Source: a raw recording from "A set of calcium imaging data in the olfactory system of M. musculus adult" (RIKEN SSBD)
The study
In vivo two-photon GCaMP imaging of the adult mouse olfactory system, from sensory neurons to mitral/tufted cells, comparing activity during nasal airflow and during odors at several dilutions.

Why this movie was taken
It is one trial of a concentration series that also has butyric acid, other 'Hex' dilutions and a no-odor blank. The mouse is living and tracheotomized, with artificial sniffing, one cycle per 0.6 s (inferred). Olfactory bulb mitral/tufted cells, probably their dendrites in glomeruli (inferred), express GCaMP3, brighter when calcium rises. Odor: 'Hex' (hexanoic acid or hexanal), 1:8100, read from the file label. Stimulus times were not recorded; onset near 55 s is inferred from other trials. Both panels show the same 509 x 24 µm strip, 0.66 µm per displayed pixel. Top: fluorescence, fixed contrast. Bottom: dF/F against the 48-53 s mean, blurred: black no change, red +30%, yellow +80%, white +150% or more, blue -25%, cyan -50%. 207 frames, 0.106 s apart, each the mean of 3 scans, cover 48.0-69.8 s of a 73 s recording. No motion or bleaching correction, so drift or focus shifts can mimic signal.

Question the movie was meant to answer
Does mitral/tufted fluorescence change around the inferred odor time or with the sniff cycle at this dilution, and if so where and when?

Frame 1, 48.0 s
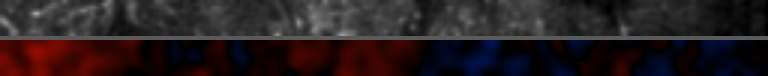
Mitral and tufted cells, the output neurons of the mouse olfactory bulb, carry the GCaMP3 seen here, and the strip probably crosses their dendritic tufts in several glomeruli. Each glomerulus collects axons from sensory neurons that share one odorant receptor. Those axons release glutamate onto the tufts, while periglomerular and granule cells return inhibition, so output can rise or fall. Depolarization and spikes admit calcium, which brightens GCaMP3. In other work, nasal airflow alone drives sensory axons in about half of all glomeruli, partly because some sensory neurons are mechanosensitive [PMC13116878]. Here artificial sniffing should deliver that drive about every 0.6 s, and dilute 'Hex' will probably arrive near 55 s, testing whether odor adds to, reshapes or suppresses the airflow rhythm.

At this moment, before the inferred odor, the network is not uniform. Tissue at one end of the strip, with bright curved processes that are probably dendrites, sits about 10–15% above its baseline mean, and a mid-strip domain is raised by about 5%. Both patches are roughly 75–80 µm long, close to the median glomerular diameter of about 78 µm in young adult mice [PMC12686850]. The other half is near baseline or slightly below. This could be one phase of airflow-driven or spontaneous activity, but a single frame cannot exclude slow drift or a focus shift.

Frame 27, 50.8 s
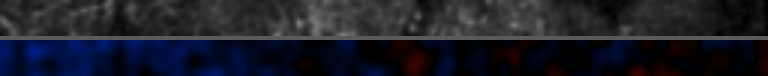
The output neurons are already following the sniff before any odor, and neighbouring glomerular territories do so at different phases. In the end domain with the curved processes, GCaMP3 peaks about 8–17% above baseline at 48.5, 49.2, 49.8 and 50.4 s, with a trough between each pair: one rise per 0.6 s artificial sniff. The mid-strip domain swings by about ±6%, slightly earlier in each cycle. The domain beyond it does nearly the opposite, peaking at 48.2, 48.8 and 49.4 s, about 0.25–0.3 s away from the end domain's peaks. The phase is steady within each territory and steps at its borders, one of them the dark gap beside the mid-strip domain.

That pattern is what airflow-driven input to separate glomeruli should give, with the phase set by receptor timing and periglomerular inhibition. In other work, resting mitral and tufted firing also follows respiration, a burst being followed by inhibition [PMC5179112]. Sideways tissue movement at this rhythm is far too small to produce such swings. A depth shift would hardly reverse sign at glomerular borders, although without a calcium-insensitive marker it is not fully excluded.

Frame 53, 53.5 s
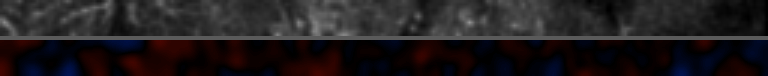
The output neurons keep their sniff rhythm while the end domain's resting level slowly sinks, still before the inferred odor. In that domain GCaMP3 continues to peak every 0.6 s (51.0, 51.5, 52.1, 52.8, 53.4 s), but the peaks slip from about 7% above baseline to 6% below, and the troughs reach about 15% below at 51.9 and 53.1 s, before the last peak returns to baseline. Two processes therefore overlap: a fast airflow-locked swing and a drift over seconds, probably a change in ongoing input, inhibition or neuromodulation.

The other territories hold their levels and their phases. At 51.7 s the tissue beside the end domain is raised by about 6–9% while the end domain is low, with a sharp boundary between them. The mid-strip domain peaks at 52.1 and 52.8 s, while the domain beyond the dark gap peaks at 52.4 and 53.0 s, at up to 8%, again about half a cycle apart. A later odor response must exceed these swings.

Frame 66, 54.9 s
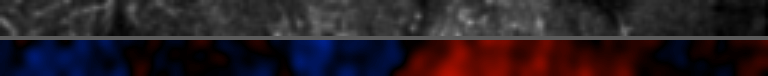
The domain beyond the mid-strip patch ends this interval just starting to rise: GCaMP3 goes from about 4% to 13% above baseline between 54.8 and 54.9 s, up to about 20% locally, over roughly 140 µm, long enough for one large glomerulus or two neighbours. The mid-strip and end domains are meanwhile about 5% below baseline. This falls close to the inferred odor time, but the same domain peaked at about 10% at 54.2 s, one sniff earlier, so a single frame cannot separate an odor response from its ordinary airflow-locked peak.

The end domain continues its own sniff cycle, low at 53.7 s, raised about 6% at 54.0 s, 9% below at 54.3 s, 10% above at 54.6 s and falling again by 54.9 s. These falls of several percent per 0.1 s are small enough for calcium dropping from an actively maintained level, so they do not require tissue movement. Only a rise that outgrows this cycle and lasts several frames would argue for odor drive.

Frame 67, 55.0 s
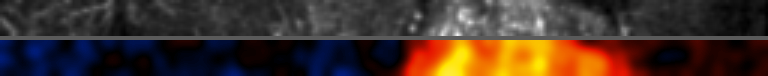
The output neurons in the domain beyond the mid-strip patch are now probably firing a strong synchronous burst: GCaMP3 climbs from about 13% to 50–60% above baseline on average in 0.1 s, and up to about 85% in places, several times the earlier sniff-locked swings. The 54.9 s rise, which I left open, now looks like the start of this event. Its timing fits odor arrival, with 'Hex' probably driving receptor axons to release glutamate onto the tufts, opening calcium channels there.

The response is selective. It fills about 140 µm, stops sharply at the dark gap, and leaves the mid-strip and end domains near or slightly below baseline, as expected if only one or two glomeruli receive the matching receptor input. Puncta and processes brighten in place, so sideways movement is unlikely; a focus shift would have to act only on this domain. A no-odor trial of the same field shows no such rise at this time. Persistence over the next frames would strengthen the odor reading.

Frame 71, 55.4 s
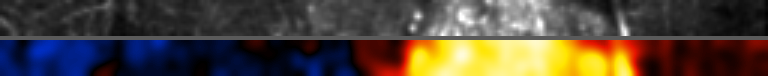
The mitral and tufted cells of the responding domain hold the burst, which is the persistence I asked for, so odor drive is now the better reading. GCaMP3 climbs to roughly 120–130% above baseline in the middle of the domain by 55.2 s, then eases to about 105–120% by 55.4 s. Firing probably peaked early, as odor reached the receptor axons, and then slowed, while lingering calcium and slow GCaMP3 decay kept the signal high. A single inhalation could produce this; a fresh rise about 0.6 s after the last would point to sniff locking.

The thin process at the domain's far edge lags, averaging about 20% at 55.0 s but 60–70% at 55.3–55.4 s, and it is still climbing while the domain eases. It may be a dendrite of a later-recruited cell, though it also sharpens, so a small focus change could contribute. The edge of the mid-strip domain facing the gap rises too, by about 12%, perhaps from dendrites or out-of-focus light of the active glomerulus.

The end domain falls to about 10% below baseline by 55.4 s. That is its usual place in the sniff cycle and no larger than the lows before the odor, so lateral inhibition is not needed to explain it.

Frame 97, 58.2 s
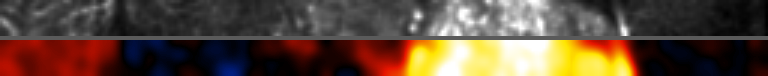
Each sniff now renews the responding glomerular domain's drive, so its output neurons fire in an odor-carrying rhythm. GCaMP3 peaks at 55.7, 56.4, 57.0, 57.5 and 58.2 s, one peak per 0.6 s, on a plateau that never falls below about 85%. The peaks decline gently from about 137% to 119%, which probably reflects mild receptor adaptation or growing inhibition. The rhythm has also changed phase: before the odor this domain peaked about half a cycle away from the end domain, and now it peaks within about 0.1 s of it. Odor input probably arrives at a different point of the sniff than the airflow signal did, and overrides it.

Neighbours change too. The tissue between the end and mid-strip domains sits about 3% below baseline and loses most of its sniff rhythm, and the tissue past the far edge loses nearly all of its own, as expected if the active glomerulus recruits lateral inhibition. The edge of the mid-strip domain facing the gap stays about 16% up.

The end domain keeps cycling and its highs climb to 14–21%. A no-odor trial shows a similar rise of this domain from about 57 s, so odor need not cause it.

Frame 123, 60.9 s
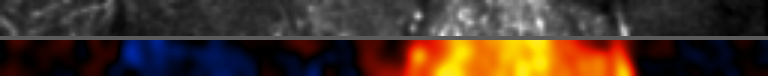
The output neurons of the responding domain are still driven once per sniff, but ever more weakly. GCaMP3 peaks at 58.8, 59.3, 60.0 and 60.6 s slip from about 119% to 100% above baseline, and the troughs between them from about 78% to 60% by 60.9 s, the lowest since the early rise at 55.0 s. The swing itself, about 30–40%, is kept, so each inhalation still brings effective odor while the standing level wanes. Receptor adaptation, falling odor concentration or growing inhibition could cause this, and the movie does not separate them.

The end domain cycles almost together with it, peaking at about 30% at 58.8 s, 26% at 59.4 s and 18–19% at 60.1 and 60.6 s. That steady 0.6 s period makes locking to the sniff hard to doubt.

The tissue between the end and mid-strip domains stays about 3–4% below baseline on average, down to about 10% in places, with its rhythm still nearly absent. Lateral inhibition from the active glomerulus is the likeliest cause: in a no-odor trial the same tissue dips by a similar amount but keeps its rhythm, so the lost rhythm is the better sign.

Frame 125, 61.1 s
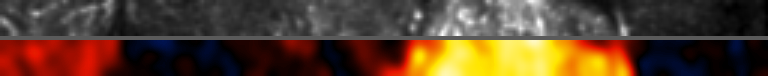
The output neurons of the responding domain are driven again. GCaMP3 in its middle recovers from the 60.9 s trough of about 60% to 86% above baseline over two frames, and to about 100% in the central band, so that trough was not the end of the response. A rise this quick fits renewed firing, as another sniff brings odor to the receptor axons and their glutamate reopens calcium entry in the tufts. It comes about 0.6 s after the 60.6 s peak but is weaker, so the odor drive is still waning.

The end domain climbs with it, from about 3% to 21%, on its own regular cycle. The tissue between the end and mid-strip domains lifts from about 5% below baseline to level, perhaps because inhibition there is easing or its airflow rhythm is returning; a single rise cannot tell. The thin far-edge process dips slightly and recovers, a flicker too small to show tissue movement.

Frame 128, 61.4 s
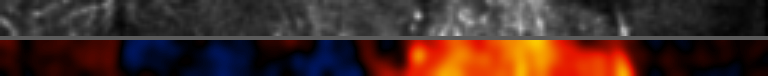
The mitral and tufted cells of the responding domain lose signal after a weak last peak. GCaMP3 in its middle passes from about 86% at 61.1 s to 76% at 61.2 s and 44% at 61.4 s, clearly below the 60.9 s trough of 60%. The fall follows a smooth decay, roughly consistent with a time constant near 0.4 s, as expected when calcium entry stops and existing calcium is pumped out and unbinds from GCaMP3. The deeper low suggests that the last sniff carried little odor, though only a missing peak would prove it.

The end domain drops with it, from about 22% to 5%, but this is its usual swing after a sniff peak. The tissue beside it slips back to about 3% below baseline. These falls need no shared tissue movement: each fits calcium leaving the cells, and the tissue past the far edge does not dim. The raised level of the responding domain still favours odor-driven calcium.

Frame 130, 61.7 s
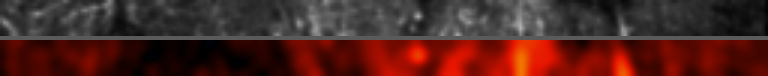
The output neurons of the responding domain keep losing signal while the rest of the strip goes through its next sniff peak, so the odor has probably left the airflow. Across 61.4–61.7 s, GCaMP3 in the domain falls from about 35–45% to 18–20% above baseline outside the central band, without the rebound that every sniff brought since 55 s. A central band near 45%, one punctum and the far-edge process stay brighter, perhaps because calcium clears more slowly there or some cells still fire.

The surrounding territories show what airflow alone still does. The end domain rises from about 5% to 10%, the mid-strip domain from 4% below baseline to 12% above, and the tissue between them from 3% below to 3% above, its first clear sniff peak since the odor began. The tissue past the far edge, flat during most of the odor, jumps from about 1% to 12%. Return of the rhythm just as the responding domain falls silent fits release from lateral inhibition.

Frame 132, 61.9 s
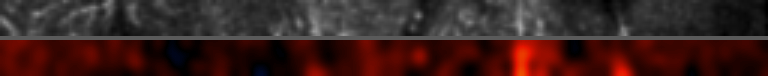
The responding domain's output neurons have now almost stopped their odor-driven activity. GCaMP3 there falls across 61.7–61.9 s from about 20% to 5–10% above baseline, straight through the sniff peak that its neighbours show. Without new receptor input, calcium channels in the tufts probably close while pumps and exchangers clear the remaining calcium; the steady decay, with a time constant near 0.4 s, fits that.

Clearance is uneven. The central band keeps about 31% on average, up to 40%, and the brightest part of the far-edge process nearly 30%. These may be thicker dendrites that clear calcium slowly, or a few cells still firing.

The end domain peaks at 61.8 s, near 14%, about 0.6 s after its last high, and the mid-strip domain and the tissue past the far edge pass their own peaks of about 12% at 61.7–61.8 s. The airflow rhythm therefore outlasts the odor in the surrounding glomeruli, while the domain that carried the odor no longer follows it.

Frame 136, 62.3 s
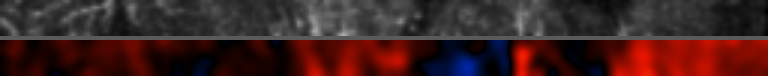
The responding domain's output neurons have finished their odor response, and the tissue past the far edge begins a response of its own. Between the dark gap and the central band, GCaMP3 falls from about 7% above baseline to 4% below it by 62.2–62.3 s, locally about 13% below, perhaps because local inhibition outlasts the odor input. The central band fades more slowly, from about 31% to 21%, as expected of lingering calcium.

Tissue past the far edge, across almost 100 µm, dips to about 2% at 62.0 s and climbs to 20% by 62.3 s, against swings of only 2–4% before the odor. This is far more than a phase of the old rhythm, and fits an odor-offset response, probably rebound as lateral inhibition lifts; OFF responses are known, though uncommon, in glomeruli [PMC3578271]. A no-odor trial lacks it, whereas stronger 'Hex' trials show it at the same time.

The mid-strip domain also has an enlarged sniff peak, from about 2% below to 15% above baseline. The end domain dips about 4% at 62.1 s and recovers on its usual cycle.

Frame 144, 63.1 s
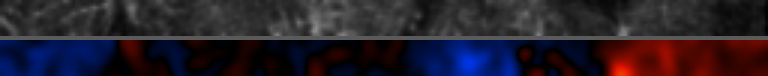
The responding domain's output neurons have passed from the end of excitation into a deepening undershoot. Its central band fades smoothly from about 21% above baseline to level, as expected of calcium being cleared. The tissue between it and the dark gap goes from about 4% to 11% below, locally nearly 20%, with no sniff-cycle rebound at all. Its ordinary airflow-driven activity, visible before the odor, seems to be silenced; outlasting inhibition or reduced receptor input could explain this.

The end, mid-strip and far-edge territories keep cycling: high near 62.3–62.4 s, low at 62.6–62.7 s, high again at 62.8–62.9 s and falling by 63.1 s. The far-edge tissue, however, swings on a raised level, with peaks of about 20% and troughs of 7–11%, so its offset response persists beneath the rhythm. The 0.1 s falls, about 5–7%, are within what calcium decay can produce.

The punctum at the far edge stays raised near 20–25%, up to about 37% at its core, perhaps through separate local activity.

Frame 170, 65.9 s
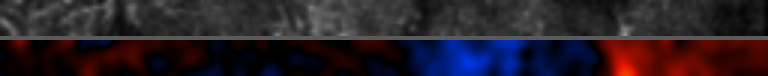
The responding domain's output neurons stay silenced rather than returning to baseline. From the dark gap to the central band, GCaMP3 remains about 11–14% below baseline, up to about 20% locally, and the sniff rhythm this tissue carried before the odor is absent. Losing both the standing level and the rhythm points to lost ongoing activity rather than bleaching or slow focus drift, which would leave the rhythm. Prolonged inhibition or adapted receptor input could hold it. The central band ends about 8% below baseline, so the odor-evoked calcium there is probably cleared.

The end domain keeps one peak per 0.6 s (63.6, 64.1, 64.7, 65.4 s and rising again at 65.9 s) around a mean about 8% low, reaching 18% below at 64.4 s. The far-edge tissue's offset response wanes, its sniff peaks slipping from about 20% to 12%.

The far-edge process stays raised, averaging 15–30% with bright parts at 35–55%. It also pulses every 0.6 s, about 0.2 s after the tissue beyond it. That could be its own sniff phase, though its sharpening allows some local tissue movement.

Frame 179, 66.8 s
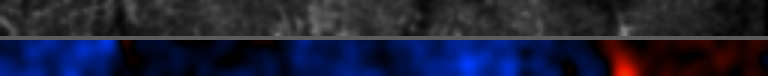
The output neurons outside the responding domain continue to follow the sniff, with no renewed odor response. GCaMP3 in the end domain is about 5% above baseline at 66.0 s, 10% below at 66.2–66.3 s, near baseline at 66.5–66.6 s and low again by 66.8 s. The mid-strip domain follows the same cycle, ranging from about 1% above to 9% below. Two lows 0.6 s apart continue the series seen throughout.

The waveform suits calcium. The swing is close to sinusoidal, with rise and fall of similar duration, as slow GCaMP3 should give when driven every 0.6 s. Each territory also keeps its own phase: the far-edge tissue turns down about 0.1 s before the end domain and the mid-strip domain slightly before it, so the rhythm is probably set glomerulus by glomerulus rather than by one movement of the tissue.

The responding domain's core stays about 13–14% below baseline and does not join either cycle. Lasting inhibition or reduced receptor input remain the likelier explanations.

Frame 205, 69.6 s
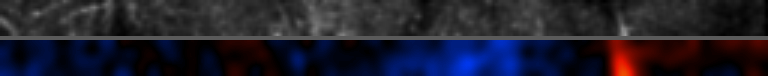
The output neurons of the responding domain stay depressed, with no second odor response. GCaMP3 in the domain's core remains about 12–15% below baseline, now over 7 s since it crossed below, and still lacks a sniff rhythm. The end and mid-strip domains return to within a few percent of baseline at their sniff peaks, so strip-wide bleaching is unlikely; lasting inhibition or a drop in receptor input could each hold the core down.

The other territories keep their rhythm without a break. The end domain is low at 66.8, 67.5, 68.1, 68.6 and 69.3 s and peaks about midway between. At 67.3 s the tissue beside it is still about 4% up while the end domain is already falling, one more sign that each territory follows the sniff in its own phase. The far-edge tissue's offset response has nearly faded, with peaks down to about 6%.

The far-edge process drops to about 8% above baseline at 68.6 s, then returns to about 23% by 69.1 s and keeps pulsing with the sniff. Local firing or a small tissue movement could each produce that.

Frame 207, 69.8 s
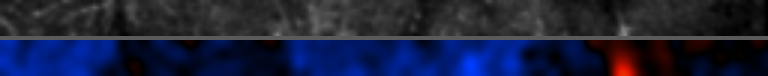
The output neurons of the end and mid-strip domains go through another fall of the sniff rhythm. GCaMP3 drops within 0.2 s from about 4% to 13% below baseline in the end domain and from about 2% to 11% below in the mid-strip domain. This low comes about 0.6 s after the one at 69.2–69.3 s, which itself followed 68.6 s by 0.6 s. A fall of this size is within what calcium clearance can give once the airflow drive of one inhalation ends. The tissue between these domains falls only slightly, as expected of territories with their own strength and timing of input.

The responding domain's core stays about 14% below baseline, without recovery as the excerpt ends. This trial therefore shows one sustained, sharply bordered rise of about 6–7 s starting near the inferred odor time, probably an odor response, followed by silencing of that domain's airflow rhythm. Locking of activity to the 0.6 s sniff period is clear in the surrounding glomeruli, and during the odor in the responding domain as well.

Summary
Sensory axons sharing one odorant receptor excite mitral/tufted dendrites within a glomerulus, and local interneurons shape their output; GCaMP3 reports the resulting calcium. From 48 to 54.8 s the output neurons followed the artificial sniff in every main territory, one swing per 0.6 s, by about ±2–6% and at different phases; the end domain also drifted over seconds. At 54.9–55.0 s one domain about 140 µm long, probably one large glomerulus or two neighbours, began a strong rise, reaching about 120% by 55.2 s. It then peaked once per sniff until 61.1 s, the peaks waning from about 137% to 86%. Meanwhile the rhythm nearly vanished beside the end domain and past the far edge. From 61.2 s the response decayed with a time constant near 0.4 s, more slowly in a central band. The domain's core then stayed 10–15% below baseline, without its sniff rhythm, to 69.8 s. The tissue past the far edge instead rose from 61.6 s to about 20% and faded over several seconds, probably an odor-offset response. The end and mid-strip domains kept cycling throughout.

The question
Yes. Fluorescence changes strongly around the inferred odor time: one domain rises at 54.9–55.0 s and stays high for about 6–7 s, roughly ten times its earlier swings, with a sharp border at the dark gap. The no-odor trial of this field never exceeds about 8% there at that time, and trials at 1:2700 and 1:100 respond in the same place, so this is very probably an odor response at 1:8100, although the stimulus time was not recorded. Fluorescence also follows the 0.6 s sniff period, before, during and after the odor and in the no-odor trial. Phases differ between territories and step at their borders, and sideways movement at this rhythm is far too small to explain it. Depth movement is not fully excluded without a calcium-insensitive marker. During the odor the responding domain's rhythm grows to about ±19% and shifts by nearly half a cycle.

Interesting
1. After the odor, the responding domain's core loses both its standing signal and its sniff rhythm for over 7 s. The 1:2700 trial repeats this and the no-odor trial lacks it, so I am confident that it is neural rather than drift. At 1:100 the domain is instead raised and strongly rhythmic just afterwards, so simple receptor adaptation is not enough. Inhibition outlasting the odor is a rival; imaging receptor axons and blocking GABA receptors locally would separate them.

2. Odor shifts the responding domain from opposing the end domain to nearly matching it, while the end domain's phase barely moves. Airflow and odor input may arrive at different points of the sniff, or odor may override inhibition. Confidence in the shift is high, in its cause low. Recording airflow and odor together, and imaging receptor axons, would test this.

3. Neighbouring tissue loses its sniff rhythm during the odor, and the tissue past the far edge overshoots when it ends, in all three 'Hex' trials examined but not in the no-odor trial. Lateral inhibition followed by rebound is the likeliest reading, with moderate confidence. The end domain's own rise is not part of this, because it also occurs without odor. Silencing the responding glomerulus with light would test the link.

